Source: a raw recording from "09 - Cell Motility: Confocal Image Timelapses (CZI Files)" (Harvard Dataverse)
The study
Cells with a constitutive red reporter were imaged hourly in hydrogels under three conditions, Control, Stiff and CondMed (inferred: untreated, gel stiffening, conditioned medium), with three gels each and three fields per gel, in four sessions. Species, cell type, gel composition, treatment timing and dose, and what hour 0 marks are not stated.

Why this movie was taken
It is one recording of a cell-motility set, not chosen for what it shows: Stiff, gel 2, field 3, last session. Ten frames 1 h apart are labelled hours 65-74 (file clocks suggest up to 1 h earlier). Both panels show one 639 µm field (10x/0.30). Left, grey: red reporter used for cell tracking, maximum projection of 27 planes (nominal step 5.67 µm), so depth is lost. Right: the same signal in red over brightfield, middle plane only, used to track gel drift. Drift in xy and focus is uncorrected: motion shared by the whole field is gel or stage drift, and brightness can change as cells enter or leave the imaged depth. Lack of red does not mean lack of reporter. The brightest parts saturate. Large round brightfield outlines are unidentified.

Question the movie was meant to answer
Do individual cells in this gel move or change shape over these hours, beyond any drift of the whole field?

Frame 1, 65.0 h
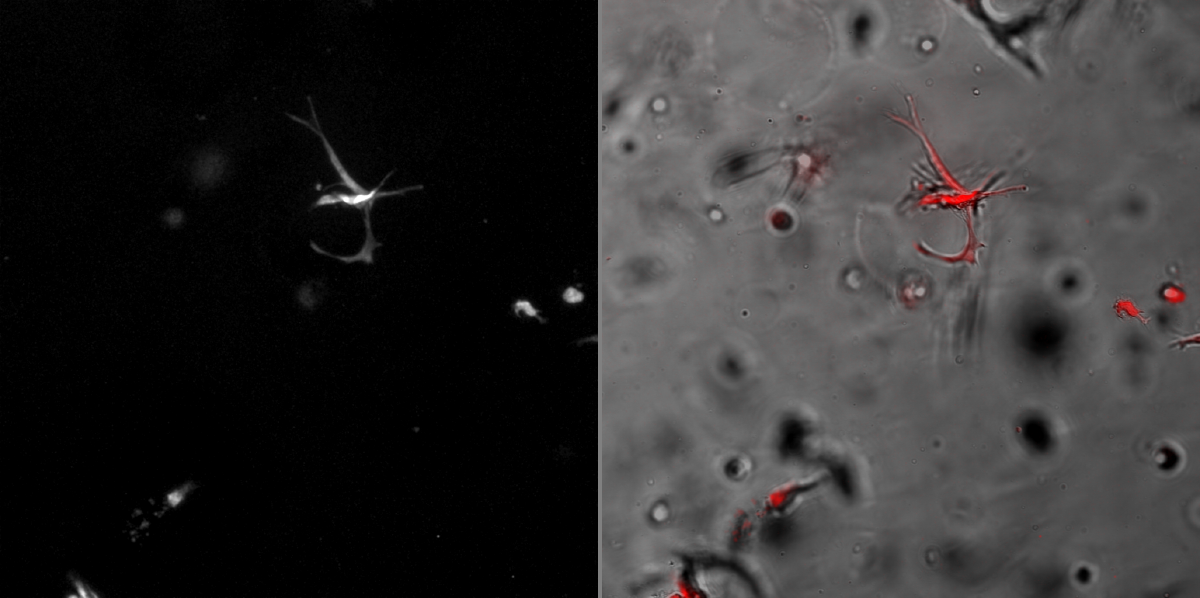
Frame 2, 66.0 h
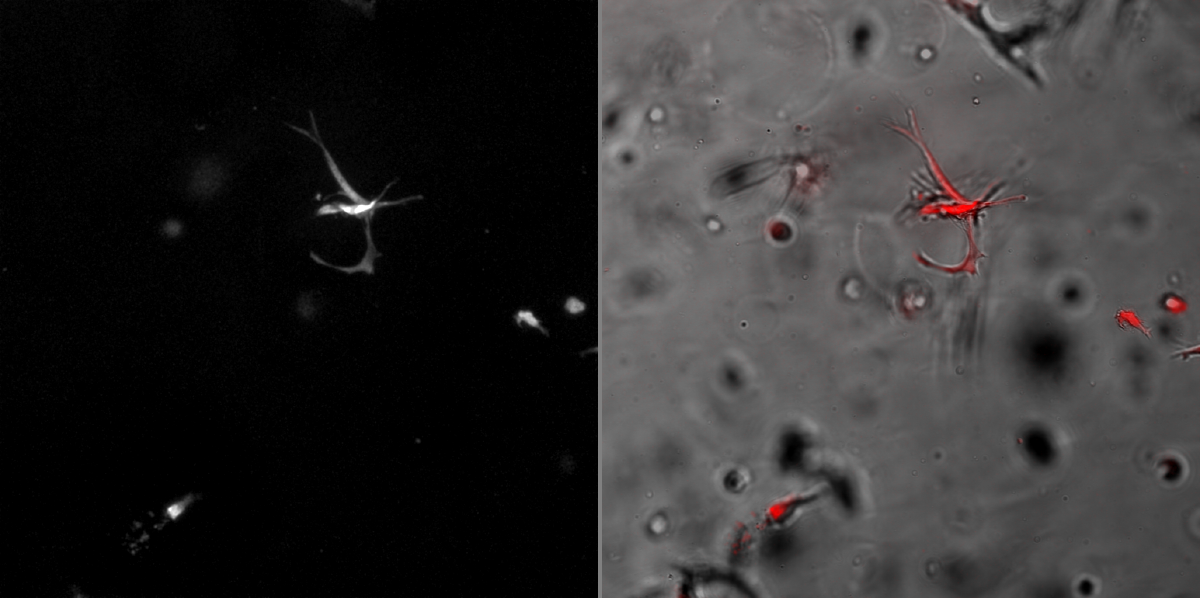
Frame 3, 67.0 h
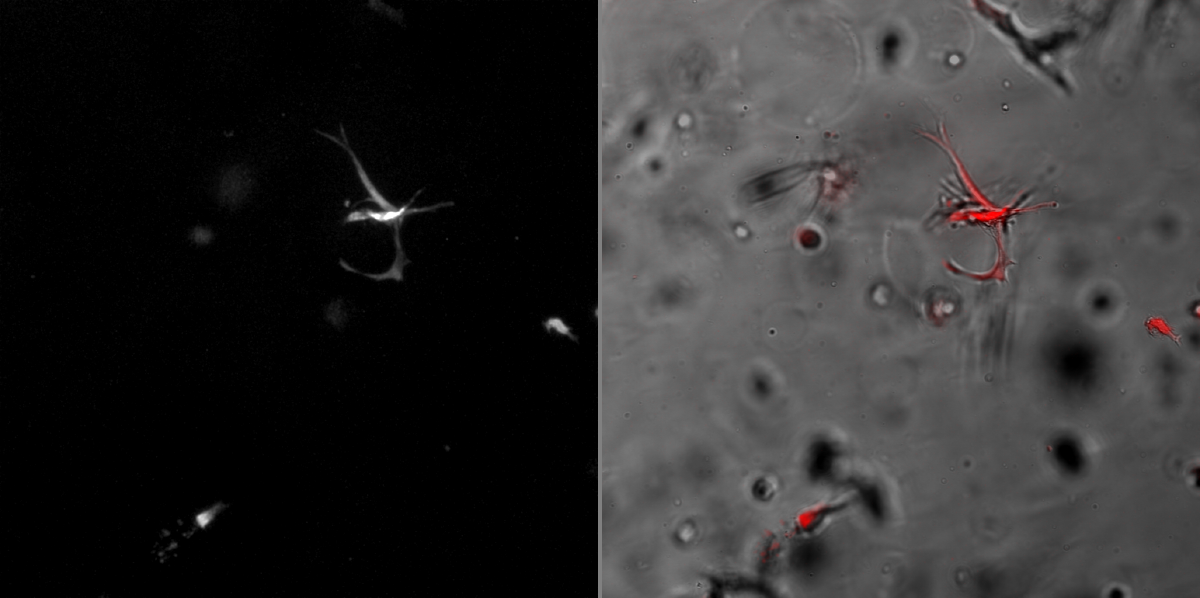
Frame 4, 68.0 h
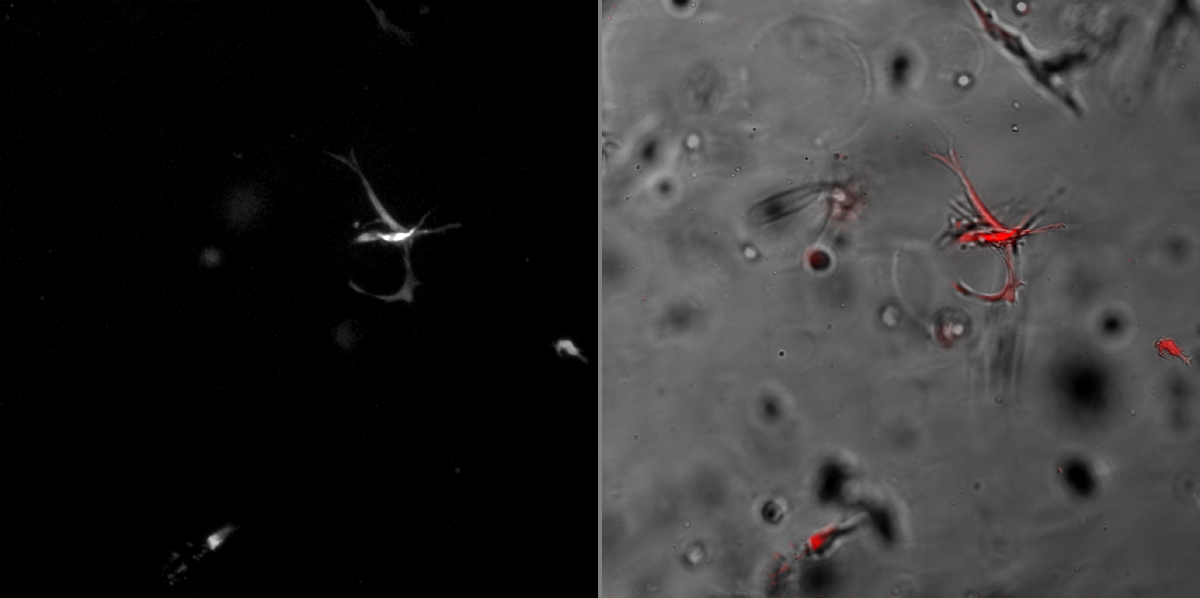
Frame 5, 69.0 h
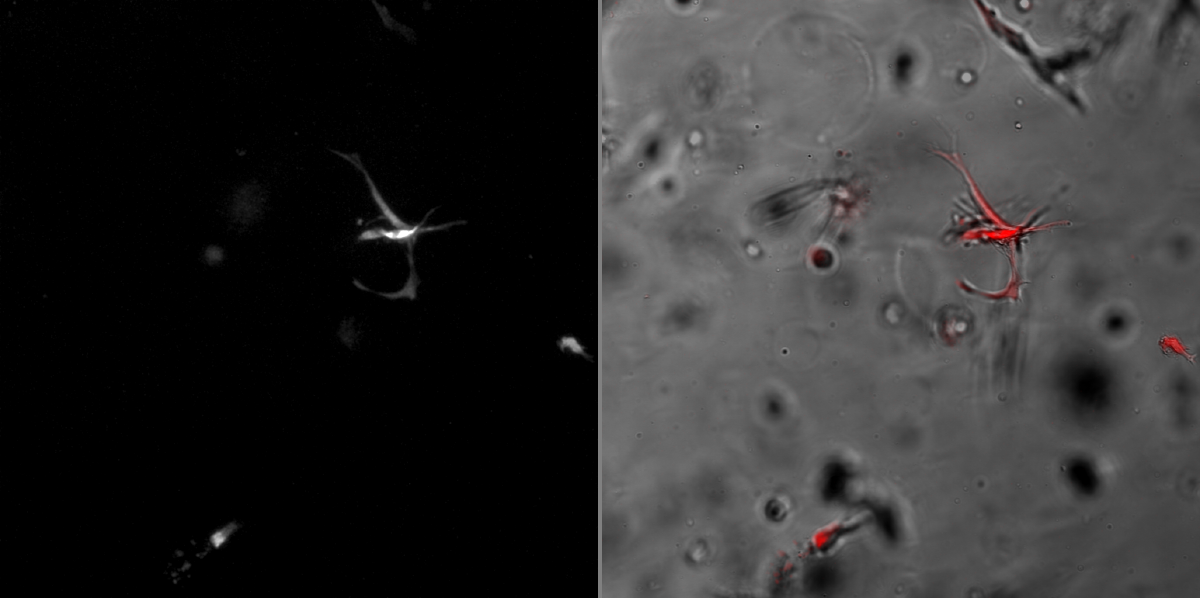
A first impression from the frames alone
The gel expands progressively and unevenly by about 3% over nine hours. Seen, from measurements in the earlier notes: widely spaced marks separate by about 1% by 67 h, 2% by 70 h and 3% by 74 h, on top of the shared drift. The other two Stiff gels also expand, while the few Control and CondMed fields viewed contract slightly. Inference: the matrix may be swelling or relaxing days after hour 0, so cells labelled 'Stiff' could also experience a slow strain. Added crosslinks would normally be expected to limit swelling, which makes the sign interesting. Motion of marks in depth, tilt or focus drift could contribute.

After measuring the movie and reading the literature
Stiff-labelled gels expand while comparison gels shrink
In one nine-hour session, marks in one field from each of three gels labelled 'Stiff' moved apart by about 1.7-2.7%, fastest at the start, while marks in two untreated gels and one conditioned-medium gel drew together by about 0.3-1.4%; the cause is not known.

Is the material around the cells stretching, or only sliding? Marks in the brightfield stretch apart in 3 of 3 Stiff fields and draw together in 3 of 3 comparison fields, all from one session. Depth tracking, cell-free gels, beads and swelling measurements were unavailable, so the cause is untested.

In the main movie the mean in-plane stretch is 1.1% by 67 h, 1.8% by 70 h and 2.4% by 74 h. Following 144 marks individually gives 2.7%, with 97% of widely spaced pairs longer. Artificial stretches were recovered correctly. The stretch is uneven, 3.0% vertically and 1.9% horizontally, and slows from 0.76% to 0.13% per hour. Stiff gels 1 and 3 expand by 1.65% and 2.58%; two Control gels shrink by about 0.5% and one CondMed gel by about 1%. Direct first-to-last matching is poor in Stiff fields, so the final value is uncertain by several tenths of a percent.

The microscope itself cannot explain opposite signs among fields imaged in turn. A z shift specific to Stiff gels, seen through slightly diverging light, remains the main optical rival. Red structures alone reproduce the sign in 5 of 6 fields (main 2.26%, Stiff gel 3 2.13%), but not in Stiff gel 1, at -0.81% with large errors. There, 3 of 4 round outlines grew and one did not; a Control outline did not shrink and a CondMed one did. Stretch does not vary with blur as blur-proportional parallax would require, but that test is blind to a uniform z shift.

The best reading (inference) is gels adjusting their water content, with the Stiff gels moving in the opposite direction. Time constants of 3.8-5.4 h in Stiff and 1.3 and 2.4 h in Control suggest a disturbance near the start of the session; the record names none. Added crosslinks usually reduce swelling: an enzyme-stiffened PEG gel fell from about 36 to 12 (PMC6473751). Expansion would fit if stiffening added hydrophilic polymer, or if gels were recovering from a shrunken state. Neither is shown.

The practical consequence is firmer than the mechanism, and holds whether the cause is gel or optics: after removing only the shared shift, marks over 150 px from the centre of the main field still move outward by a median 6.7 um in nine hours. Brightfield-based local correction is needed before comparing motility across conditions.

Swelling is known. What remains new is this condition-specific case during cell tracking, not found in the searches made. The full z-stacks, earlier sessions and cell-free gels with beads would decide.

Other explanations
1. Brightfield parallax from a z shift (non-telecentric illumination): about 12%. Depth was not measured. The blur test excludes only shifts proportional to blur, not a uniform z shift specific to Stiff gels. Against it: red projections in main and Stiff gel 3; red in Stiff gel 1 was uninformative or contrary.
2. Scanner or stage magnification drift: under 2%. Opposite signs in one session. Sudden shared xy jumps at hours 67-69 occur in all three conditions.
3. Tilt or bending: about 4% as main cause; roughly 12 degrees of change would be needed for 2.4% (inference). May add unevenness.
4. Gel softening or cell proteolysis raising swelling: about 10%. Fits the sign, not the fast start and slowdown.
5. Cell traction or growth: about 3%. Field-wide expansion is hard to get from inward pulling; red structures are living, so red strain can include cell shape change.
6. Tracking artefact: about 2%; warps recovered, individually followed marks agree.
7. Warming or evaporation alone: gives one sign unless stiffening reverses the response.
Projection or processing: the main measurement is from the single-plane brightfield, so maximum projection did not produce it; a single plane is what allows rival 1. Frames were uniformly shrunk, which cannot produce time-varying or opposite-sign strain. A nine-hour excerpt cannot show when it began.

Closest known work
Nearest opened: PMC6473751. Enzyme stiffening of PEG-peptide gels raised modulus about 1 to 4 kPa and lowered volumetric swelling about 36 to 12 after 6 h plus overnight wash. Same: swelling changes with stiffening. Differs: opposite sign, bulk end-point. Left as new: an in-plane expansion restricted to the Stiff label, during cell tracking, with opposite sign in comparison gels.
PMC7156543 (opened): stiffenable PEG gels weighed every 12 h to swelling plateau; bulk, not during imaging.
PMC10900776 (opened in part): gels stiffening over 21 days; no in-plane strain in passages read.
PMC9980292 (opened in part): PEG lung-mimic gels swollen at least 18 h before use; background.
PMC3137636 (opened in part): 3D-gel cell tracking; 'drift' there is tracker drift.
PMC9817118 (not opened; abstract): particle tracking of nanopaper swelling; same method idea.

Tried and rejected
Direct frame 1 to frame t matching loses most marks late in Stiff fields; not used for the late figure. Red-channel strain in Stiff gel 1: -0.81%, contrary in sign, but few moving structures and hourly errors up to 0.5%. Sharp-versus-blurred comparison as a full parallax test: withdrawn; it rejects only blur-proportional shift. Outline growth as a stand-alone proof: mixed, 3 of 4 in Stiff gel 1, 0 of 1 shrinking in Control, 1 of 1 in CondMed. Steady swelling at one rate: rejected; the rate decays about six-fold. Earlier sessions and other fields per gel were not opened (five-movie limit; only 65-74 h offered).

